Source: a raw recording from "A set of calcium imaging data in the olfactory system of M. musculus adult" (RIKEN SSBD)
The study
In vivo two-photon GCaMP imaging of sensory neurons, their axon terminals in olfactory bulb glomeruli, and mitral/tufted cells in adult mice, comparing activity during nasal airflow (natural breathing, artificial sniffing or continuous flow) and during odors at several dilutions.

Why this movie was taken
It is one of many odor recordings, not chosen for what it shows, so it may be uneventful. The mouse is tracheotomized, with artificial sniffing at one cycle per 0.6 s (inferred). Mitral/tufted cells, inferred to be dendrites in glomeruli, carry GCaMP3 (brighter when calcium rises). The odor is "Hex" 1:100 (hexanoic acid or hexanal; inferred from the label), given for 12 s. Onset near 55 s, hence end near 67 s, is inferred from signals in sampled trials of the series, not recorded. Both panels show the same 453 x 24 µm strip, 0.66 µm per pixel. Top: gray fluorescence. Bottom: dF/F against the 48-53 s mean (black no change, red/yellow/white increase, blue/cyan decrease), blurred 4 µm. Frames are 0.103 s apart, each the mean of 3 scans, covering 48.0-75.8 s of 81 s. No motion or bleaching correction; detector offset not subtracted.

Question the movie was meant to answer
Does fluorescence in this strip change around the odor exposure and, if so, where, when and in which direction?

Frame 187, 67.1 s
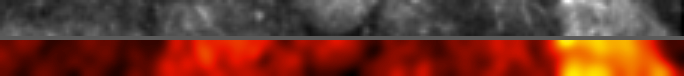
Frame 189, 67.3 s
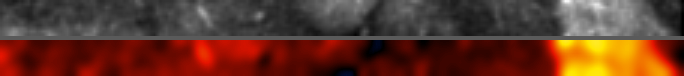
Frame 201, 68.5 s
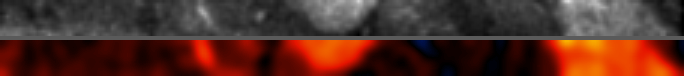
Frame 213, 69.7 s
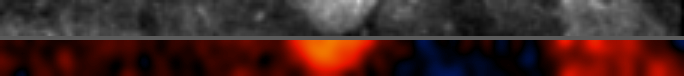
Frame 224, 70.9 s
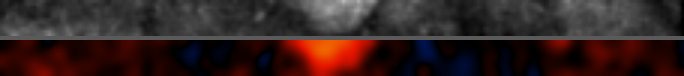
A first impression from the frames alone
The far-end glomerulus gives an off response larger than its late odor response. Seen: as the other patches fall after 67.0 s, this one climbs to about 90% above baseline at 67.6 s, against last odor-driven peaks of 62-67%. It then decays over about 4 s in shrinking sniff-locked pulses. Known: some mitral/tufted cells respond to odor offset or falling concentration. Inference: lateral inhibition may lift as neighbours quiet, or receptors or axons may recover from depolarization block or too strong a stimulus. Lingering odor alone should not exceed the response to the odor itself unless the stimulus was past its optimum. The notes report the same surge in three other trials labeled with this odor.

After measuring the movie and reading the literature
One odor channel surges after odor removal
In a mouse's smell centre, one cluster of nerve-cell branches became about half again as active just after a strong 12-second odor ended as in the odor's last seconds, in all four recordings of one strip; fading odor acting while inhibition lifts is the likeliest cause but was not tested.

When the 12 s odor ends, four of the seven patches measured in this strip (B, B2, D, E) fall to 0.11-0.29 of their late level, but the far-end glomerulus brightens. This happened in 4 of 4 trials of one strip. Its highest peak after offset is 0.90-0.95 dF/F against 0.58-0.66 for the last odor peaks, and its sniff-averaged level rises 1.5 to 1.8-fold. The gray panel agrees. Lateral drift is under half a micron where read, saturation is small, and the internal pattern of the patch is unchanged in 4 of 4. Averaging three scans per frame cannot raise one patch while its neighbours fall. The first reader's observation stands, with one limit: the surge beats only the adapted late response and is about 70% of the response in the first two seconds.

The reader missed a companion. A middle patch, C, drops to near baseline at offset and then regrows sniff-locked pulses that are largest 1.4-3.2 s after offset and still present at 7.4 s. They are strong in three trials and weak in the first.

What causes the surge is untested: there is no blank, dilution, concentration trace or axon recording. My best explanation, about 50%, is that odor fades rather than vanishing, and a glomerulus held below its maximum at full strength is released as its neighbours fall. Neighbours drop 0.4-0.6 s before F exceeds its late level, and F's usual downturn within each sniff, 129-149 ms ahead of patch B, is lost at that moment. Print supports the premise: nearly half of mouse mitral/tufted glomeruli respond less at high than at intermediate concentration, attributed to inhibition.

Three results go against this reading. Patch B2 rises about as early as F yet does not surge, so sensitivity judged by onset does not predict the surge. C's weak first trial would also fit odor carry-over or contamination. And a steady slide of the pulses later in the sniff, which I first took as a sign of fading odor, is mostly an error in the assumed sniff period; only a single step of 11-35 degrees in C survives. Recovering sensory neurons (22%), pure circuit rebound (15%) and a contaminant at valve closure (11%) therefore remain open.

Off responses in mitral cells and glomeruli are known, as are units that respond to falling concentration. Against the nearest paper opened, PMC13066794, what remains new is an odor-excited glomerulus surging at removal under fixed artificial sniffing. The likely source paper could not be opened and may plot this trace. It is a repeatable single-strip case of a known kind.

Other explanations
(a) Sensory-neuron origin: over-driven (depolarization block, spike shrinkage) or adapted receptor neurons recovering as odor falls, about 22%. For: same sniff locking, decay and dependence on residual odor. Against: F was strongly modulated all through the odor, not silenced. Not separable without axon-terminal imaging.
(b) Circuit rebound or disinhibition of airflow-driven input with no residual odor, about 15%. For: mitral off responses and post-odor inverted states are known; F and C pulse with airflow before odor. Against, weakly: post-odor pulses are larger than baseline pulses (F 0.07-0.08 against 0.03-0.04; C peaks 0.21-0.46 against 0.04-0.05), though rebound could enlarge them. Phase no longer counts against it.
(c) Odor surge or a different contaminant at valve closure, about 11%. Against: B, B2, D and E fall in 4 of 4. A contaminant specific to F and C is not excluded, and C growing after trial 1 would fit carry-over.
(d) Motion, focus, haemodynamic or display artefact, about 2%. Against: two panels agree, one patch only, same internal pattern in 4 of 4, sub-micron lateral drift. Focus was not measured directly.
A global change of sniff timing alone does not explain a rise in one patch while neighbours fall.

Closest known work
Nearest: PMC13066794 (opened): M/T glomerular dendrites, 5 s odors, awake; off responses from largely different ensembles, anticorrelated with on responses, including rebound of glomeruli suppressed in odor. Same: off responses in glomeruli. Left as new: a glomerulus that is itself strongly excited by the odor surging at offset under fixed artificial sniffing.
PMC11908152 (opened): M/T glomeruli, awake; nearly half rise then fall with concentration, linked to sensitivity and inhibition. Same: high-dose restraint. Differs: separate concentrations; the passages I read do not treat offset, and state that the decrease is not rapid adaptation.
PMC4219419 (opened): mitral cells occasionally show off responses, none in almost 1000 tufted pairs. Differs: somata.
PMC6397952 (opened): a subset of M/T units responds to concentration decrements. Differs: spikes, concentration steps rather than removal.
PMC3610170 (opened): apparent offset responses from sniff bursts; here the sniff rhythm is fixed (inferred).
PMC12236928 (opened): consistent early activation of the most sensitive glomeruli, later ones suppressed by a broad network; no offset result in the passages.
PMC8127944 (opened): plume tracking; excludes offsets. PMC7335155 (opened): nothing on offset found.
PMC3578271 (abstract only): juxtaglomerular cells code odor offset. PMC4585128 (abstract only): habituation of glomerular responses after long odor, attributed in its title to reduced peripheral input.

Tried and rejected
Missing sniff trough alone as the cause of the rise: rejected, peaks and whole-cycle means both rise. Display compression or colour map: rejected, gray panel agrees. Averaging of 3 scans and projection of the patch into one trace: cannot create a rise in one patch only, though it hides single cells and blurs timing to about 0.1 s. Excerpting to 48.0-75.8 s hides when C ends. Recruitment of different neurites: not supported, r = 0.96-0.98. Duplicated frames: none. Whole-field odor surge: rejected, B, B2, D, E fall. 'Larger than the odor response' as a general claim: rejected, about 70% of the initial peak. Progressive phase delay as evidence of fading odor: rejected as mostly clock error. Onset order as predictor of surge: not supported.

